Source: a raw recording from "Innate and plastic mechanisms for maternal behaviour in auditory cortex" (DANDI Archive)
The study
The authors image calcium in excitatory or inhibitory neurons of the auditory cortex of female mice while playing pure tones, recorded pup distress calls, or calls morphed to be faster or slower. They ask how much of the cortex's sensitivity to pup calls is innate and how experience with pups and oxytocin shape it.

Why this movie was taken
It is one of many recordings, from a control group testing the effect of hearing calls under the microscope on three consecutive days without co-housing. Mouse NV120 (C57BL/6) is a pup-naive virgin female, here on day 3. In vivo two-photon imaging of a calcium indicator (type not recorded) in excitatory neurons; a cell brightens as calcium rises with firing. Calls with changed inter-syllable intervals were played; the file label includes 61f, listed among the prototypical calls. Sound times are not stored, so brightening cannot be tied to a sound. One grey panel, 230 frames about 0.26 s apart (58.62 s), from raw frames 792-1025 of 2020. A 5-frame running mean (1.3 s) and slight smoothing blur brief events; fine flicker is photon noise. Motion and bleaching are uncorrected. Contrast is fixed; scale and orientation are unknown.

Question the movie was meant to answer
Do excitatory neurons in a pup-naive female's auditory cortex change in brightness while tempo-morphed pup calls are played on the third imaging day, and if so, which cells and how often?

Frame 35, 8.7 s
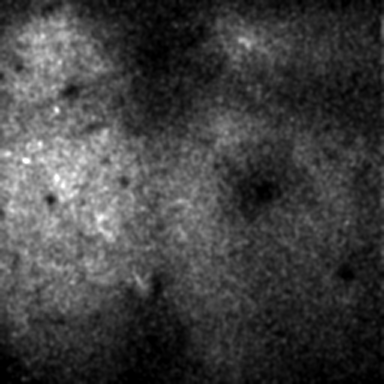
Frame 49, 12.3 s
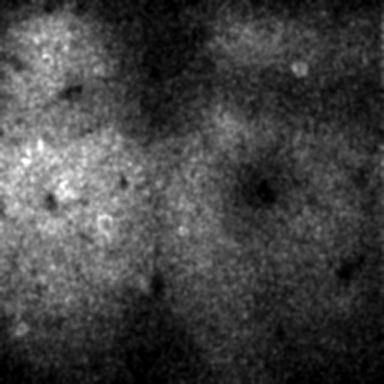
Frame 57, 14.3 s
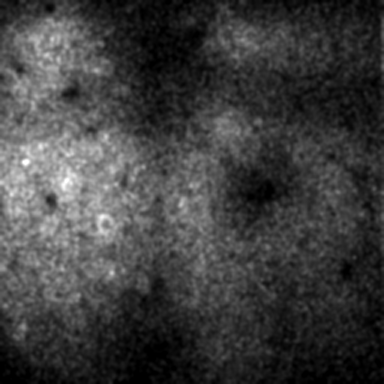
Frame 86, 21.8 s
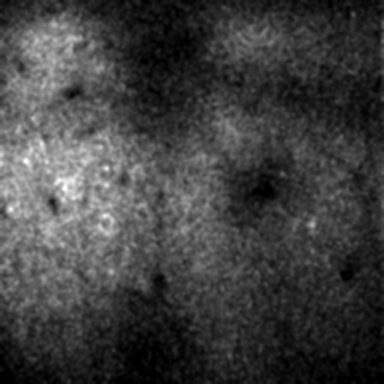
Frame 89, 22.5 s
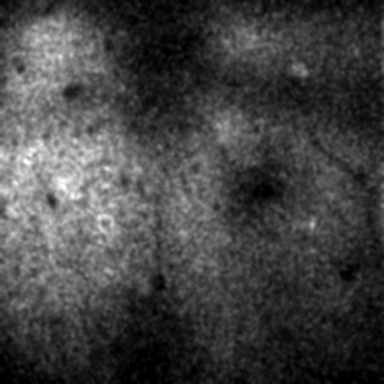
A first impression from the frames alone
The set of surge responders changes between the third and fourth surge. Seen: the dim-tissue soma is strong in surges 1-3, nearly absent in 4-5 and weak in 6; the edge process appears only in 4-6, and the two spots flare clearly in 4 and 5. The spot nearer the lower dark zone is faintly visible at rest in many earlier frames, for instance around 10-18 s, so it was in or near the plane before the switch yet did not flare strongly in surges 1-3. Inference: this weakens focus drift as the explanation for that spot and favours a change in which stimulus, state or input recruits which cells. Three surges per group is a small sample.

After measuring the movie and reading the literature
Different cells brighten at successive ten-second activity surges
In a pup-naive mouse's hearing cortex, one cell brightened strongly at the first three of six evenly spaced activity surges, while a small group that may be one unit brightened together at the last three and most at the fourth and fifth; the sounds are unknown, and ordinary sound preference, trial-to-trial variation or brief movement could explain it.

The deciding test, sorting each response by the call played, cannot be run: sound times and order are not stored. What follows shows which sites respond, not why.

The tissue brightens as a whole six times in this minute, about 10.3 s apart, on a 40-frame grid. The grid is fairly clear in the day-1 movie of this mouse but weak or absent in the other four, so that each surge is one sound is likely but inferred.

The reader's description is right. The soma in the dim upper tissue doubles in brightness in surges 1-3 (dF/F 1.11, 1.04, 1.03), is within noise in 4-5 and returns weakly in 6 (0.36). The edge process and two compact spots show nothing in 1-3, clear responses in 4 and 5, weaker ones in 6. The spot near the dark zone is visible at rest before every surge (contrast 1.41-1.55), the same before and after the switch (1.45, 1.46). Slow focus drift is therefore unlikely for that spot, as the reader argued.

Brief movement is harder to dismiss. Around the spots the tissue looks more altered in surges 3-6 than in 1-2, and the ringed cell dims in the same surges. The size does not match, though: surge 3 has the ring dip of surge 4 without spots, and surge 6 has the largest image change with weaker spots.

Nor does one group cleanly replace another. The process and spots rise and fall together (correlations 0.46-0.65) and may belong to one neuron, so only two independent units may be involved. Of 13 sites found without choosing them, four follow the split and at least three do not; surge 6 resembles neither group.

In a second recording of this field the two spots fire together again, at 2 of 5 grid positions, with the soma silent. Two of those events lack either the image change or the ring dip, which favours real activity. The spots thus form a unit that responds at some surges only. Over six movies neighbouring trials showed no general tendency to share responders (pooled p = 0.17).

The best account is sparse responses that differ between presentations, because call tempo differed, responses vary from trial to trial, or both. Averaging cannot create it, but a short excerpt can make a chance run look like a switch. The nearest paper opened reports V1 cells active on different trials; what remains here is one unexplained example in auditory cortex. The source paper could not be opened.

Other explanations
1. Brief movement in surges 4-6 bringing the spots into focus (about 15%). For: similarity of the surrounding left tissue, active sites masked, falls in surges 3-6 (by 0.021, 0.038, 0.026, 0.056) but rises in 1-2; the ringed cell's background-corrected brightness falls by 0.06, 0.06, 0.13 and 0.08 in surges 3-6; 17 of the 30 frames with a bright left spot have such a ring dip, including a left-spot event between surges at about 57 s. Against: surge 3 has the same ring dip as surge 4 and no spots; surge 6 has the largest similarity loss but weaker spots; in the second recording spots fire with unchanged similarity (grid 480) and without a ring dip (grid 520), and 39 off-surge frames of equal or lower similarity have no left spot (max 0.11). At surge 4 part of the ring dip is its surround brightening by 6%.
2. Slow focus drift between surges 3 and 4 (about 5%). For: left-spot contrast 1.19 to 1.28, about 1.3 s.e. Against: right spot, soma and edge discs and resting images unchanged. The soma is barely visible at rest, so its own plane is poorly tested.
3. Adaptation of the soma. Against: three equal responses, abrupt drop, partial return; does not explain new responders.
4. Noise or selection. Responses are far above noise (z up to 10, no equal negative blobs). The grouping is weak: best of only ten 3/3 splits; adjacent-trial similarity p = 0.012 here, 0.17 pooled.
5. Processing. The 5-frame mean cannot carry signal between surges 40 frames apart, and there is no projection. The excerpt (about 234 of 2020 frames, six surges) could by itself make a chance run look like a switch.
6. Lasting ensemble change to an identical call (about 3%): untested.

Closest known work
Nearest opened: PMC7018721 (passages), mouse V1 two-photon imaging: sparse cells, similar cells 'active on different trials', patterns changing across trials. Same: different sparse responders at successive presentations. Differs: vision, known stimuli, many cells and repeats. Left as new: only one example in auditory cortex during pup calls, without known sounds.
PMC4697675 (opened): auditory cortex local populations fall into a small number of response patterns to brief complex sounds. Differs: model abstract, patterns tied to known sounds.
PMC4971572 (not opened, abstract): rat auditory cortex layer 4, variable synaptic input to the same sound; patch clamp.
PMC5830453 (not opened, abstract): natural-sound responses sparse and differing between neighbouring cells; no within-run switch.
PMC8387235 (opened, passages): virgins' auditory cortex photometry and spikes; no cell-level switching in the passages read.
PMC11538960 (opened, passages): two-photon responses to ultrasonic calls; no such switch in the passages read.

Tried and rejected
Slow focus drift: no early/late shift in resting contrast or images. Brief movement: lateral shift at most about 1 px, but local similarity and ring brightness fall in surges 3-6, so this is weakened, not rejected. Persistence of responders across adjacent trials: without baseline subtraction nominally positive in 3 of 6 movies (p = 0.031, 0.039, 0.017); with it only this movie (p = 0.012), pooled p = 0.17. A window shifted by 10 frames gave pooled p = 0.0015, probably the decay of the same responses or slow drift. Clean two-group split: failed, surge 6 stands apart. Call identity from file length and label numbers: order cannot be recovered.

